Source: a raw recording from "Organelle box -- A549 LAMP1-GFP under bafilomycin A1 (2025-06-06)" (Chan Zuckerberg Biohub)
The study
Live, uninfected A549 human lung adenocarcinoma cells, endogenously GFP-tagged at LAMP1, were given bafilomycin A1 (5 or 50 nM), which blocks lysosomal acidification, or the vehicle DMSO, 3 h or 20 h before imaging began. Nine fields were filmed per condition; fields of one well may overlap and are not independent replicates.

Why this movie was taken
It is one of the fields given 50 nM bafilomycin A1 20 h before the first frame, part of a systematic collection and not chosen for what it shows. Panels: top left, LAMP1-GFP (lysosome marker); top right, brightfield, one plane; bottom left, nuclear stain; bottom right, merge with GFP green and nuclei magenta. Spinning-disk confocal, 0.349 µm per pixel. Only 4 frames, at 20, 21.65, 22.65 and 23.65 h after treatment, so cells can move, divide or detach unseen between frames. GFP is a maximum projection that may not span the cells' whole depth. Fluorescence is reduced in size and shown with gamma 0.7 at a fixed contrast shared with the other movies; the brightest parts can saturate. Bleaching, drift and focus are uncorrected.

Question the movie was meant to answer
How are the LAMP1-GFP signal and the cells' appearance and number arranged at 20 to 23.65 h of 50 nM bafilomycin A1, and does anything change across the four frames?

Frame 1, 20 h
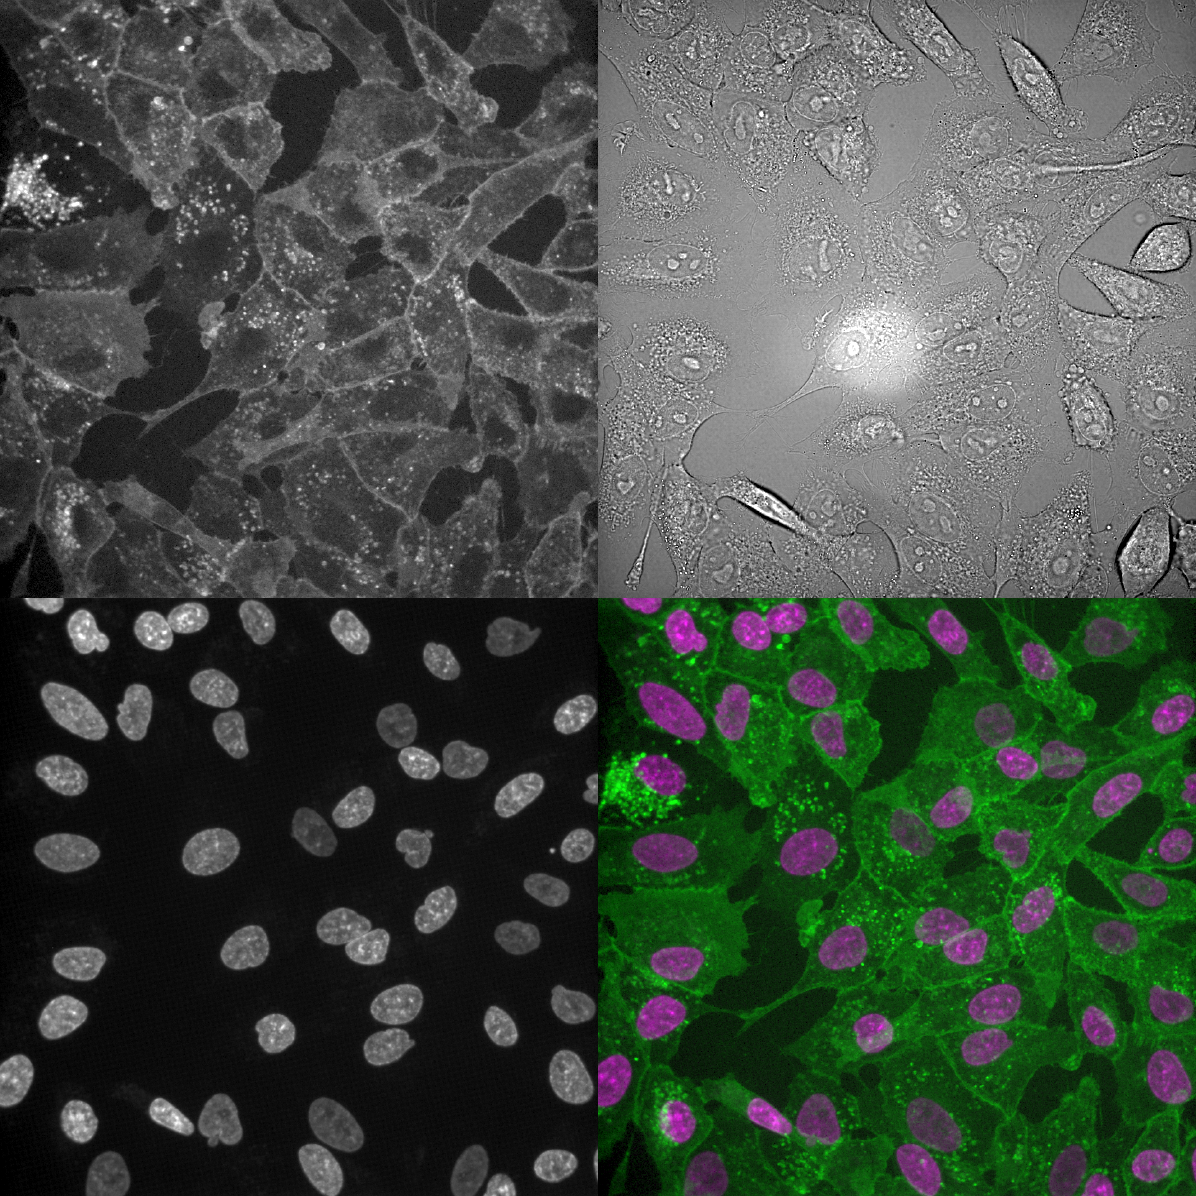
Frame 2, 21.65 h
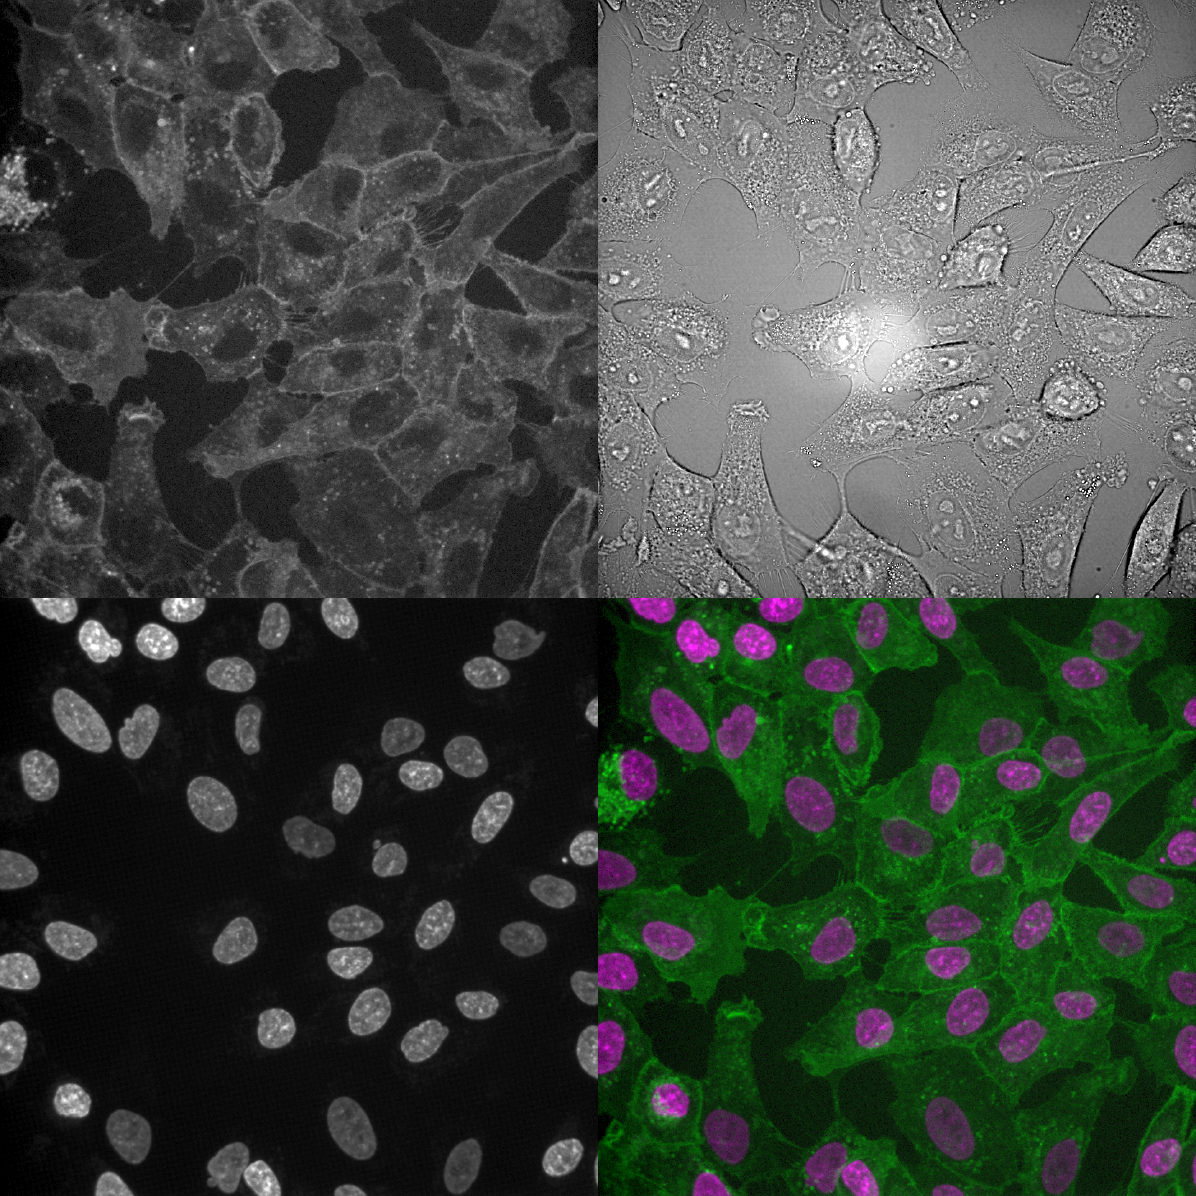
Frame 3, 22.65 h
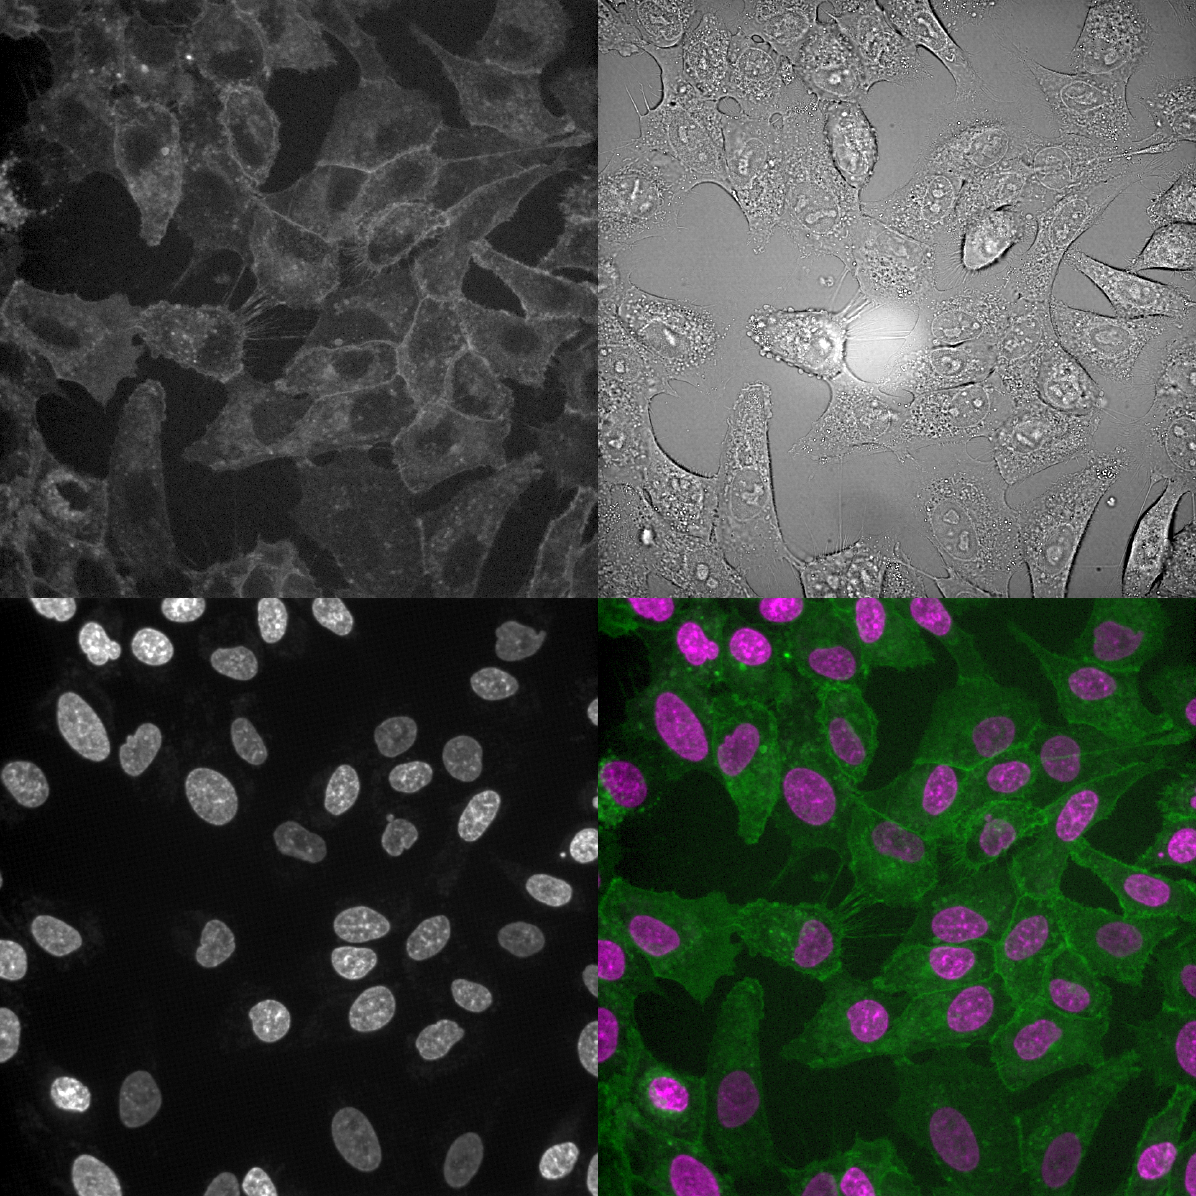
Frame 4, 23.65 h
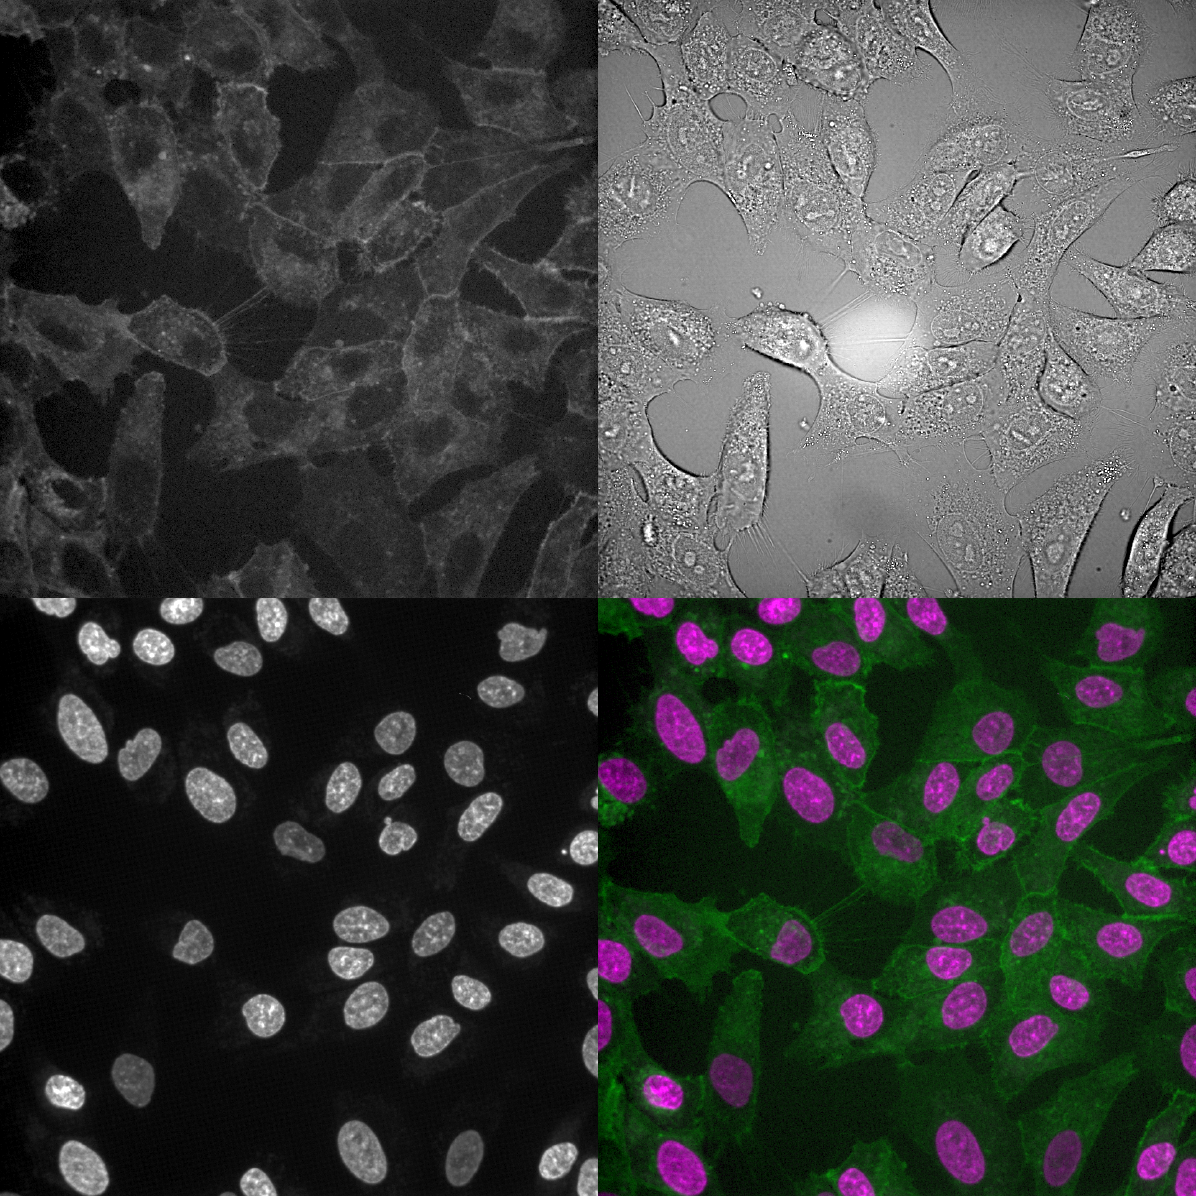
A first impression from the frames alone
LAMP1 lies in diffuse haze and sharp cell borders more than in perinuclear lysosome clusters. Seen: most cells outline their borders and fill their bodies with weak LAMP1, with scattered puncta and few dense perinuclear clusters. Earlier notes report that vehicle fields mostly show clustered puncta and weaker borders, and that a 5 nM 20 h field shares the hazy pattern. Established: LAMP1 reaches lysosomes partly through the plasma membrane, and lysosome exocytosis can deliver it there. Inference: a long V-ATPase block may raise the surface or early-endocytic LAMP1 pool by exocytosis, slower retrieval or missorting of new protein. Cell density, contact overlap and projection remain serious alternatives.

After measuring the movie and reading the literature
LAMP1 haze replaces lysosome clusters in one field
In the one usable field of cells given 50 nM bafilomycin for 20 hours, 20 of 30 measured cells had weaker clusters of the lysosome protein LAMP1, and 16 of 30 had more of it spread as haze, than nearly all of 19 untreated cells, but with one well per condition the cause is untested.

The cause is not tested here: there is one well and one usable field per condition, the same-dose replicate opened was out of focus, and no surface stain, membrane dye or z-stack exists.

Vehicle A549 cells keep lysosomes in bright clusters near the nucleus. In the field given 50 nM bafilomycin for 20 h, LAMP1-GFP fills many cell bodies as fine haze and outlines contacts, free edges and thin projections, with scattered puncta. The reader's picture is right. Of 30 measured cells, 20 had weaker clusters and 16 more haze than about nine tenths of the 19 time-matched vehicle cells; 12 of 30 had both, against 0 of 19 vehicle cells. Median haze is about 1.9 times vehicle and the densest cluster about half.

The 50 nM 3 h field is not shifted (0 of 17 with both; cluster 100). At 5 nM 20 h clusters are equally low (44), but the haze evidence is mixed: perinuclear haze is intermediate in one analysis, equal to vehicle in another, and lower than vehicle over nuclei. A dose trend is therefore seen for clusters versus vehicle, not firmly for haze.

Crowding does not explain all of it: at one or two neighbours the difference remains. Yet the cells are smaller in projection, and haze follows neighbours in several fields. A maximum projection of thicker cells, or a slab missing upper lysosomes, could produce more haze with fewer spots; this is not excluded. The two vehicle fields also differ twofold in spot-to-haze ratio, as much as the claimed effect, though their cluster values agree.

Borders are brighter only in step with haze: peak over flank is 2.1-2.4 in all five fields, so selective border enrichment is not supported. One membrane pool seen edge-on and face-on would do this, but that is inference.

I put a drug-driven shift of LAMP1 from lysosome clusters to a diffuse, partly surface pool at about 50%, with projection or shape and well differences about 20% each. Exocytosis, slow retrieval and missorting cannot be separated. Later frames are unusable, because vehicle also dims and leaves focus.

The record says only that the drug enlarges lysosomes. The nearest paper opened, PMC5542171, found little surface signal in HeLa after 2 h of bafilomycin, in line with the 3 h field. PMC5703614 reports larger, more numerous LAMP1 lysosomes after 24-48 h in PC-3, which goes against a general rule. What is left as new is the unreplicated 20 h pattern in A549.

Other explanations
1. Projection and cell shape, about 20%. Narrower, possibly thicker cells stack more membrane into a maximum projection, and a slab set near the base could miss lysosomes above, giving more haze and fewer spots together. For: main is densest (83% covered), cells are smaller in projection, haze follows neighbours in several fields, projection may not span the cell. Against: difference stays at 1-2 neighbours; lysosomes and nuclei are visible in the same frame. Not excluded; needs the z-stack.
2. Well, culture or focal difference unrelated to drug, about 20%. For: one well each; vehicle fields differ twofold in spot/haze. Against: cluster values of the two vehicle fields agree (83, 80) and both 20 h drug fields are lower (42, 44).
3. Mixed cell population, about 5%. Bright-cluster, low-haze cells occur in 1 of 22 (5 nM 20 h), 3 of 17 (50 nM 3 h) and 2 of 12 (DMSO 3 h) cells, so this type is not drug-specific.
4. GFP photophysics, bleaching or display, about 5%. De-quenching in neutral lysosomes would brighten, not dim, them; frame 1 only, shared contrast, gamma inverted. Tag side is not stated.
Within the leading reading, an endosomal or biosynthetic pool rather than surface is a live alternative: the haze is finely granular.

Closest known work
Nearest: PMC5542171 (opened, passages). HeLa with Lyso-pHluorin, bafilomycin 1 uM for 2 h, gave little plasma-membrane signal; authors say alkalinisation is not sufficient for lysosomal exocytosis. Same: lysosomal reporter and surface question. Differs: 2 h, high dose, other cell. What is left as new is only the 20 h LAMP1 distribution in A549, unreplicated.
PMC5703614 (opened, passages): PC-3, V-ATPase inhibitor 24-48 h, LAMP1 lysosomes larger and more numerous. Similar exposure, opposite punctate outcome.
PMC8657686 (opened, passages): HEK mCherry-CD63, bafilomycin raised vesicle release about 20-fold; no surface LAMP1 in passages read.
PMC5893592 (opened, passages): bafilomycin released ATP from RPE cells and astrocytes; surface LAMP1 shown for poly(I:C) only.
PMC13327611 (opened, passages): surface LAMP1 raised by SARS-CoV-2 VLP; 10 nM bafilomycin raised egress.
PMC12563051 (opened, passages): HeLa and A549, bafilomycin delays EGFR passage through early endosomes.
PMC11377567 (opened, passages): LLOMe damage raises surface LAMP1.

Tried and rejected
- First per-cell analysis: ridge mask swallowed dense clusters in DMSO cells, so spots were underestimated; replaced by blob detection. Direction for main is the same, but its haze values for 5 nM do not exceed DMSO 20 h, and this is kept as counter-evidence.
- 'Borders selectively enriched': rejected; peak/flank flat.
- 'A minority of drug-treated cells resist the shift': dropped; such cells also occur in DMSO 3 h, 2 of 12.
- Haze-versus-spots trade-off as a general rule: rejected.
- Frames 2-4: rejected; dimming and focus change also in vehicle.
- field_0_3_000000 as replicate: rejected; out of focus.
- Some automatic contacts cross gaps or clusters (a check overlay), so border values are approximate.

